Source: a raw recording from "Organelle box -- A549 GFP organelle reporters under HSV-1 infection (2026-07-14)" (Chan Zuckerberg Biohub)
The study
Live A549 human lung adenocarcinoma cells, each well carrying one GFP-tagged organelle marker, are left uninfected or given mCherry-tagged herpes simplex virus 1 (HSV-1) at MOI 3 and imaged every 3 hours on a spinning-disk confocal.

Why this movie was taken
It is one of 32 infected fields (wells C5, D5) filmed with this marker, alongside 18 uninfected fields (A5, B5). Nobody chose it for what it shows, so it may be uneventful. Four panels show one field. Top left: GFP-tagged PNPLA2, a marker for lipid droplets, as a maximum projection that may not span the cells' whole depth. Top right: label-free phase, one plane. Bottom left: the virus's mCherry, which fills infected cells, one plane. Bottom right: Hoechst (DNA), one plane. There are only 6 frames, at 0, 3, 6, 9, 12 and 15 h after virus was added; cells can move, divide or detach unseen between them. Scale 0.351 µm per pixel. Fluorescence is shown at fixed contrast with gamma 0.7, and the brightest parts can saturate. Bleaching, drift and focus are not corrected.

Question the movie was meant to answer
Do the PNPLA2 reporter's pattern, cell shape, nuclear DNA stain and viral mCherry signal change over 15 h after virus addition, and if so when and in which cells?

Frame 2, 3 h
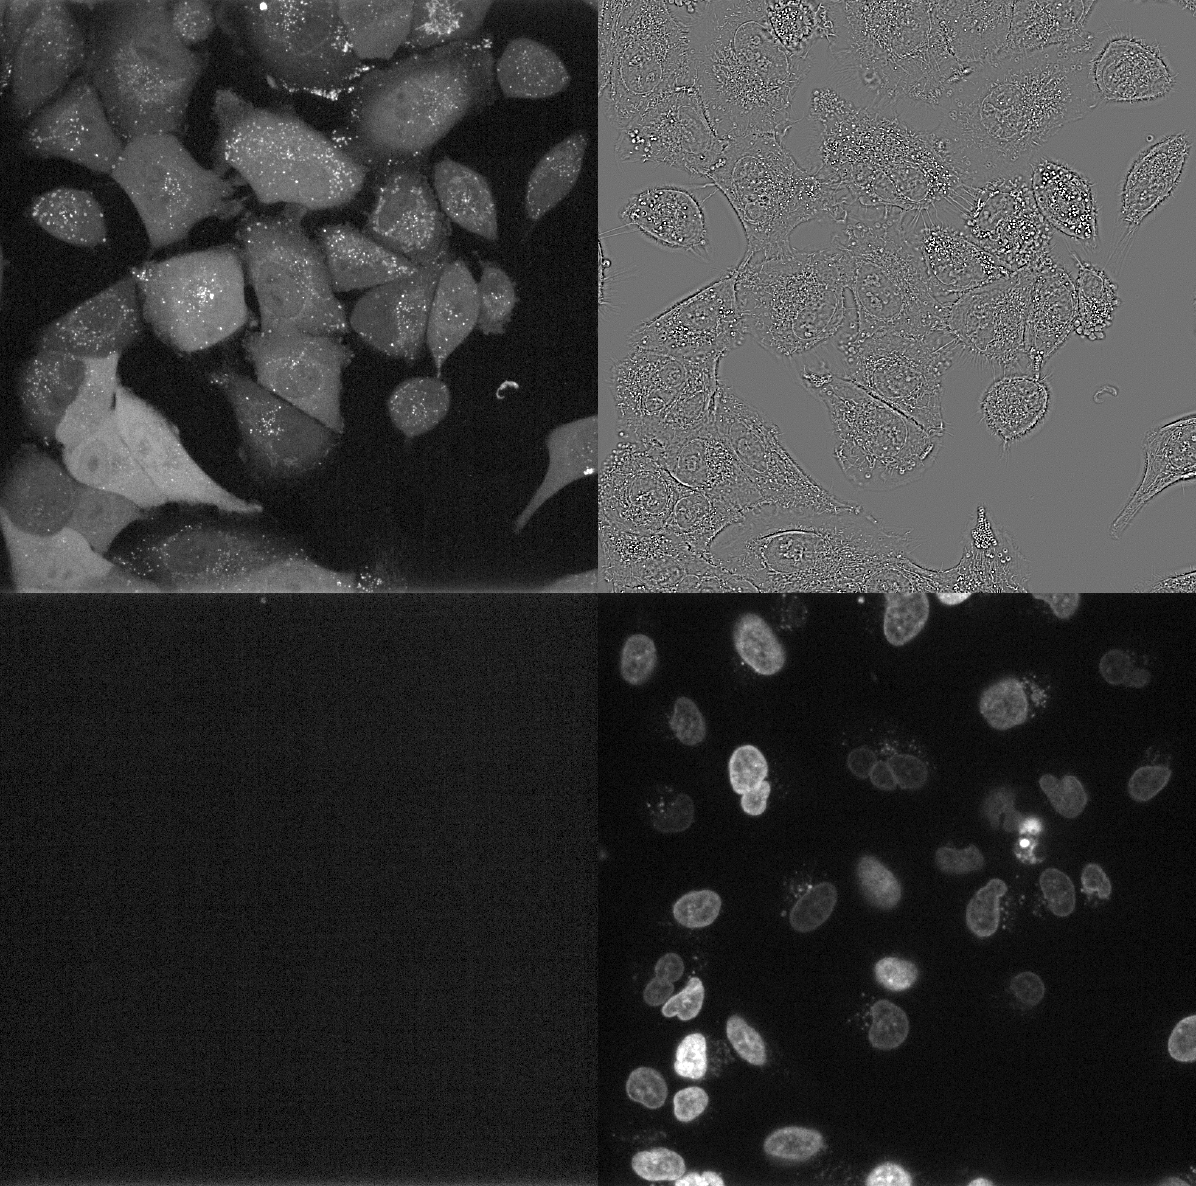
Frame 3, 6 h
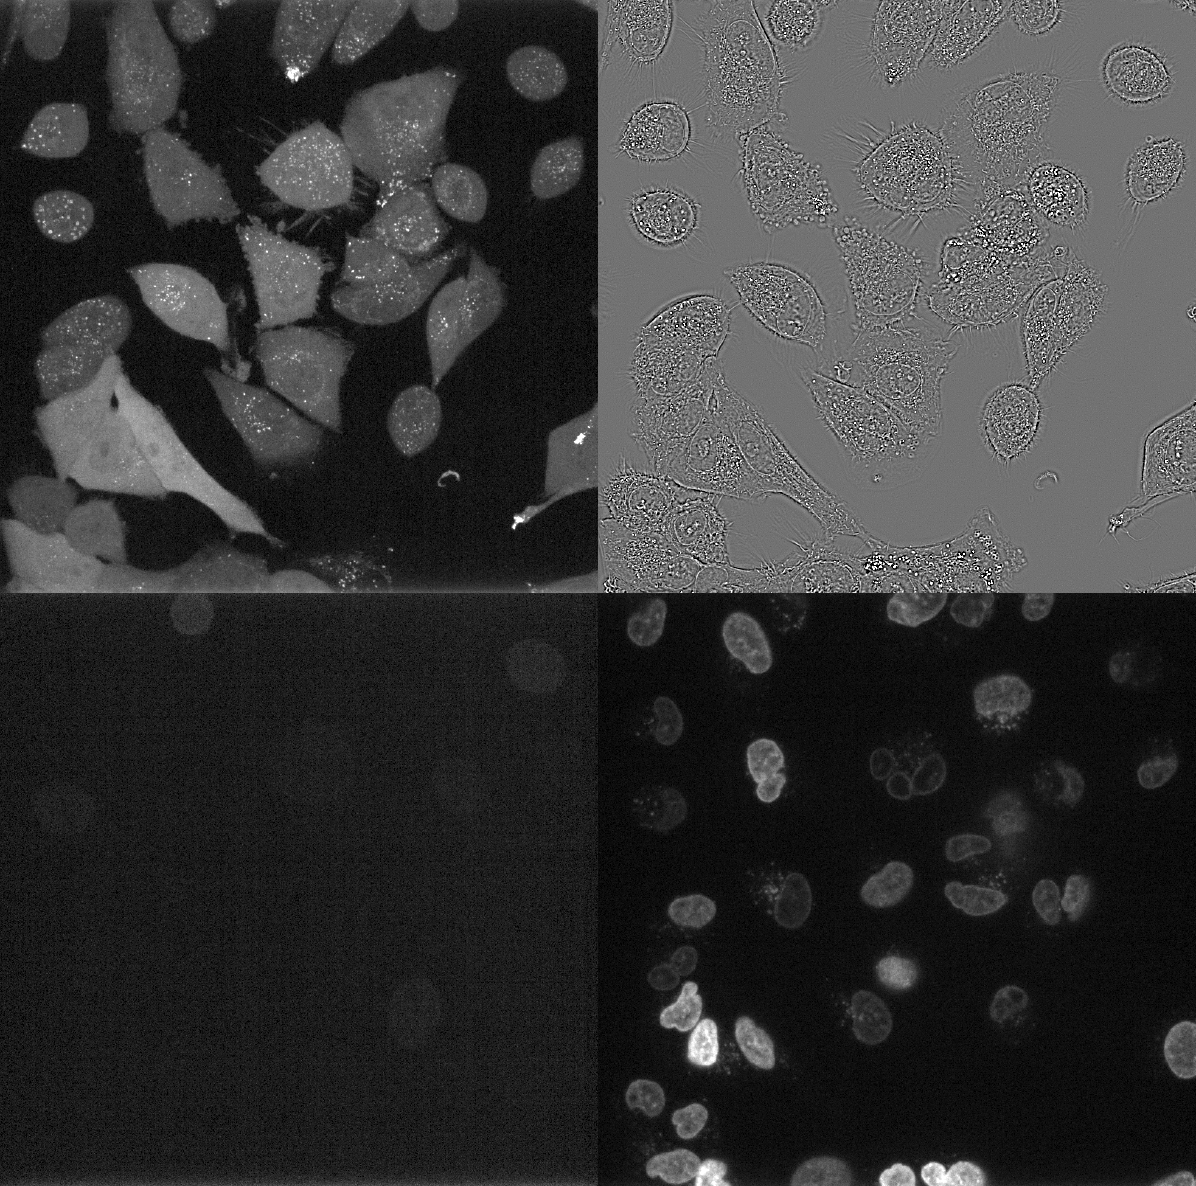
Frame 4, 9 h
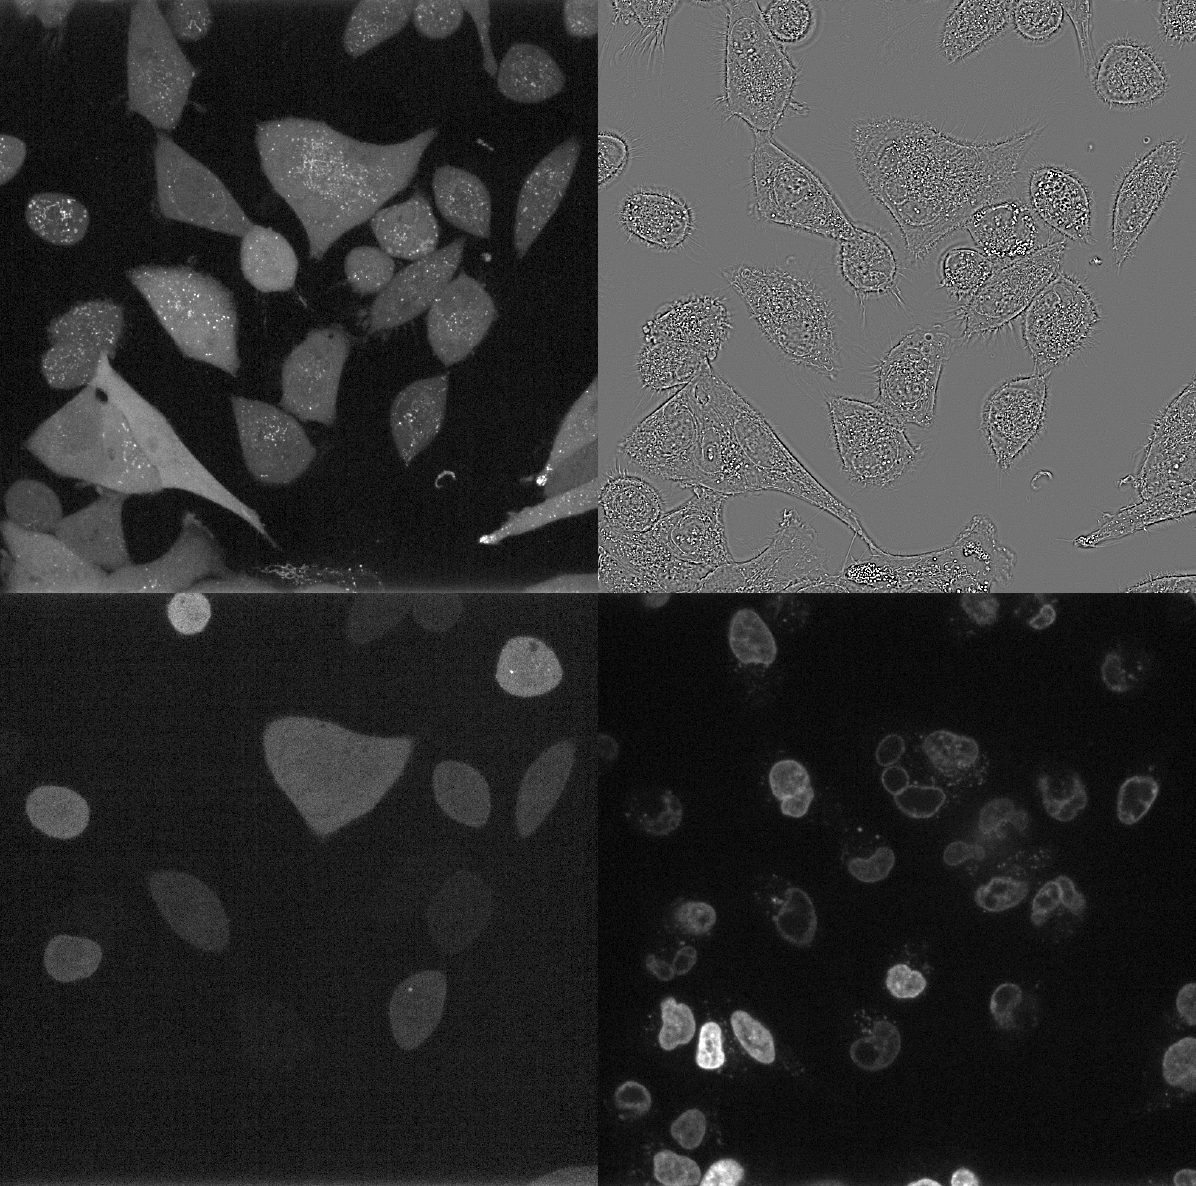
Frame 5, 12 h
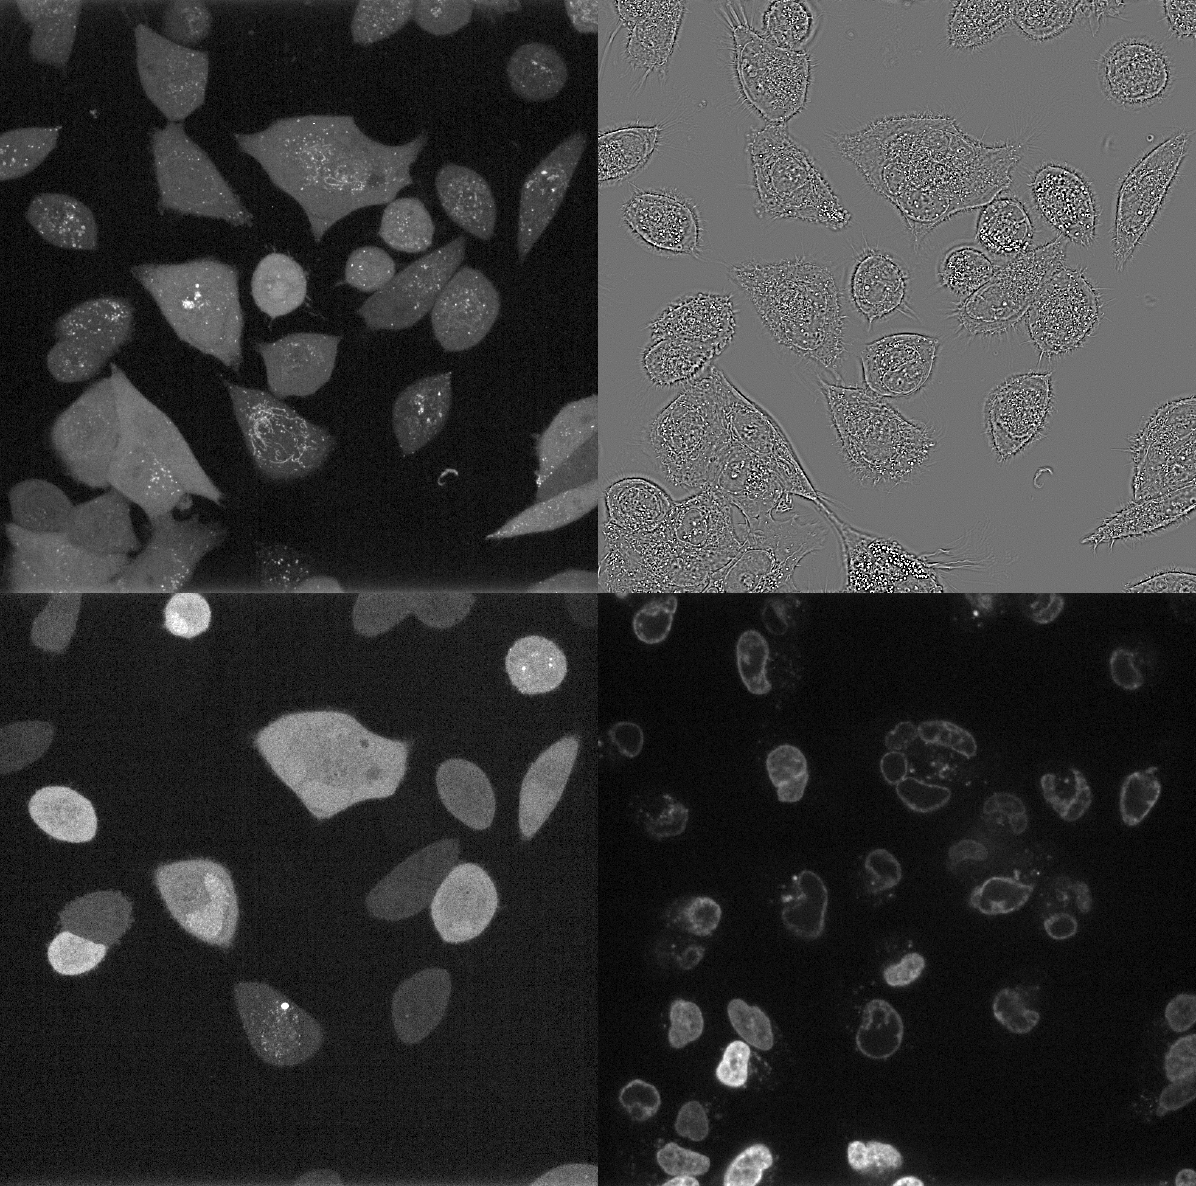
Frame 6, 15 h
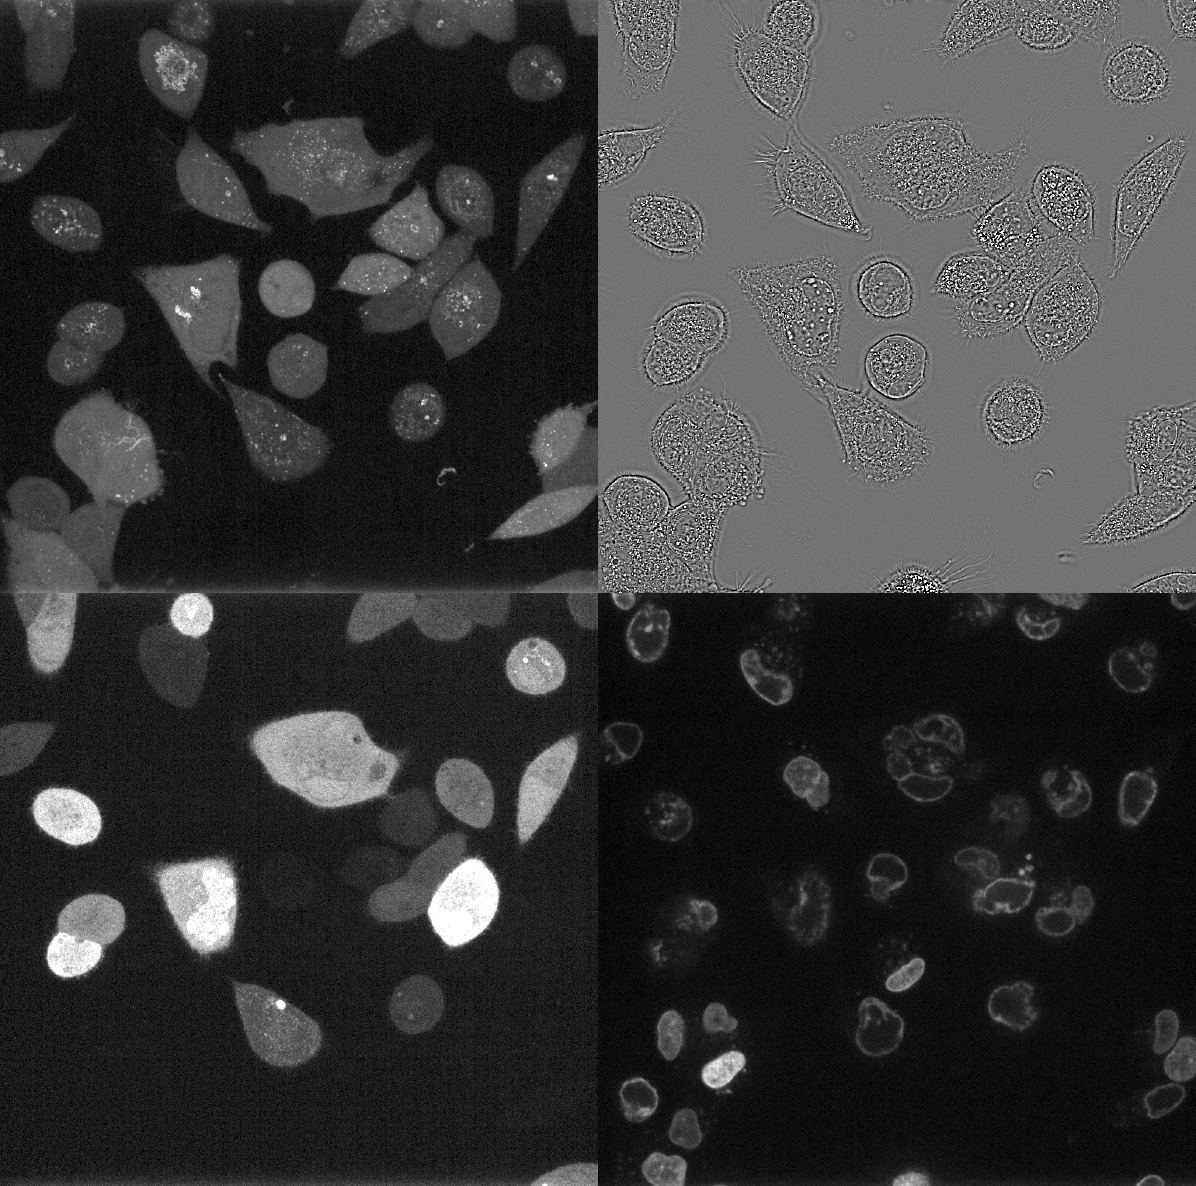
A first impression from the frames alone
Probable fusion of an infected cell with a less advanced one, followed by sequential nuclear remodelling. Frames: two outlines at 6 h become one body with even mCherry and four nuclear profiles at 9 h. Three nuclei are rimmed by then, and the fourth follows by 12 h. The touching left pair keeps a sharp bright/dim border. Known: HSV-1 glycoproteins can fuse membranes. Inference: fusion may have delivered viral products to a lagging nucleus, making a natural transfer experiment, but fusion itself fell between frames and the neighbour could have been infected independently.

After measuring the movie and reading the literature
Herpes-infected cell merges with a less advanced neighbour
In one closely measured case, a herpes-infected lung cell with three nuclei and a one-nucleus neighbour appear to merge between 6 and 9 hours after virus was added, and the neighbour's nucleus takes on the infected look only afterwards; whether the merger caused that change is untested.

What could not be tested comes first. Frames are 3 h apart and there is no membrane dye, fusion block or marked uninfected partner, so membrane opening, its viral cause and any transfer of infection are inferred.

Herpes simplex virus carries a fusion machine used for entry; at the surface of infected cells it can also join neighbours. One such event is well supported here. At 6 h a contracted cell with three nuclei touches a mononucleate neighbour with a different GFP level. At 9 h there is one body with four nuclei and no border in GFP, phase or mCherry. The merged body has 96% of the summed area and 95% of the summed GFP, and its median (236) equals the area-weighted mean of the parents (237); moving outlines by 3 px keeps this. Viral red signal, just detectable in the first cell and not in the second at 6 h, is even at 9 h (196, 188). All 17 readings from about 12 unfused neighbour pairs were less even, though two came close (1.18, 1.26 against 1.04), so evenness alone would not prove fusion. The GFP image is a projection and could hide a border; the single-plane channels also show none. Drift is small.

Repeats are few. D_5_9, another well, has one good case with GFP adding to 101%, although its outline meets the frame edge. D_5_14 has two weak candidates, one failing the area budget (156%). C_5_11 had none identified, nor did two uninfected movies, where detection is untested.

The nuclear sequence is real for this cell. The three original nuclei are rimmed by 6-9 h; the neighbour's is unrimmed at 6 and 9 h (rim/core 0.93, 0.95) and rimmed at 12 and 15 h (1.49, 1.80). Among 13 nuclei beside similar mCherry at 9 h, four scored low, but by eye only this one was large and evenly filled. That favours a less advanced neighbour that gained its mCherry by merging. It does not show that merging remodelled its nucleus: at nominal MOI 3 it may already have carried virus, and expression onset differs by over 3 h between cells (abstract).

The record has no paper and mentions neither fusion nor strain. The nearest opened paper, PMC5962101, describes HSV-1 syncytia and calls fusion rare in HSV-1 infections; PMC6832731 describes gradual chromatin marginalisation. What is left as new is a live before/after budget of one fusion and its late nucleus: a new case of a known kind.

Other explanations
1) Neighbour leaves while A respreads (about 4%): needs GFP in A to rise x1.9, its median to fall exactly to the mixture value, and a new fourth nucleus; against: checks.
2) Two apposed or overlapping cells whose border is hidden (about 4%). GFP is a projection and could hide a border; phase and mCherry are single planes and also show none. Two of 17 unfused readings had mCherry ratios of 1.18 and 1.26, so chance similarity is possible; GFP equalisation as well makes it unlikely.
3) Virus-independent fusion or re-opening of an incomplete division bridge: concerns cause, not excluded; no sensitive uninfected rate.
4) Independent infection of B, with its own nuclear clock: compatible with everything, and the main rival to the transfer idea.
5) Focus or display artefact of the nuclear rim: single-plane Hoechst varies, but the change holds at 12 and 15 h and by two measures.

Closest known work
Nearest, opened: PMC5962101, HSV-1 cell fusion and spread depend on PTP1B. Same: HSV-1-infected cells fuse into syncytia through the gB/gD/gH/gL machinery. Differs: salubrinal- or mutation-induced, Vero/BHK, ZO-1 and nuclear scoring; it says fusion 'rarely occurs in HSV-1 infections'. Left as new here: a live before/after GFP and mCherry budget for one event, and the late nucleus.
PMC8537622 (opened): review; HSV syncytia often contain no more than 10 nuclei, strongly strain dependent. No lagging-nucleus follow-up in the passages read.
PMC6832731 (opened): gradual chromatin marginalisation in HSV-1 infection, live Hoechst in Vero. Same nuclear change; syncytia not covered in the passages read.
PMC5671993 (abstract only): onset of HSV-1 gene expression varies by more than 3 h between cells.
PMC5676043 (opened by keyword): time-lapse HSV-1; the passage returned does not concern cell fusion.
PMC5977213 (opened by keyword): HSV-1 recombination; cell fusion not treated in the passages returned.
PMC4431828 (abstract only): VZV-infected cells pass viral and cellular proteins to axons; related transfer idea, different virus and target.

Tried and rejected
Automatic watershed of crowded GFP merged or split cells arbitrarily; hand outlines used, robustness ±3 px in a check. The elliptical rim measure failed for B at 12 h (1.12) and was replaced by edge-distance profiles and independent segmentation; the edge masks include some perinuclear puncta. My first draft said B's lag was ordinary because 4 of 13 nuclei scored unrimmed; viewing them showed three were poorly scored remodelled nuclei, so that statement is withdrawn. The rim score therefore misclassifies lobed nuclei. The claim that fusion is frequent enough in these wells to matter is also withdrawn: only two good events were counted. Hoechst convergence is only suggestive: single plane, fading signal, one control pair; a search returned only efflux papers.

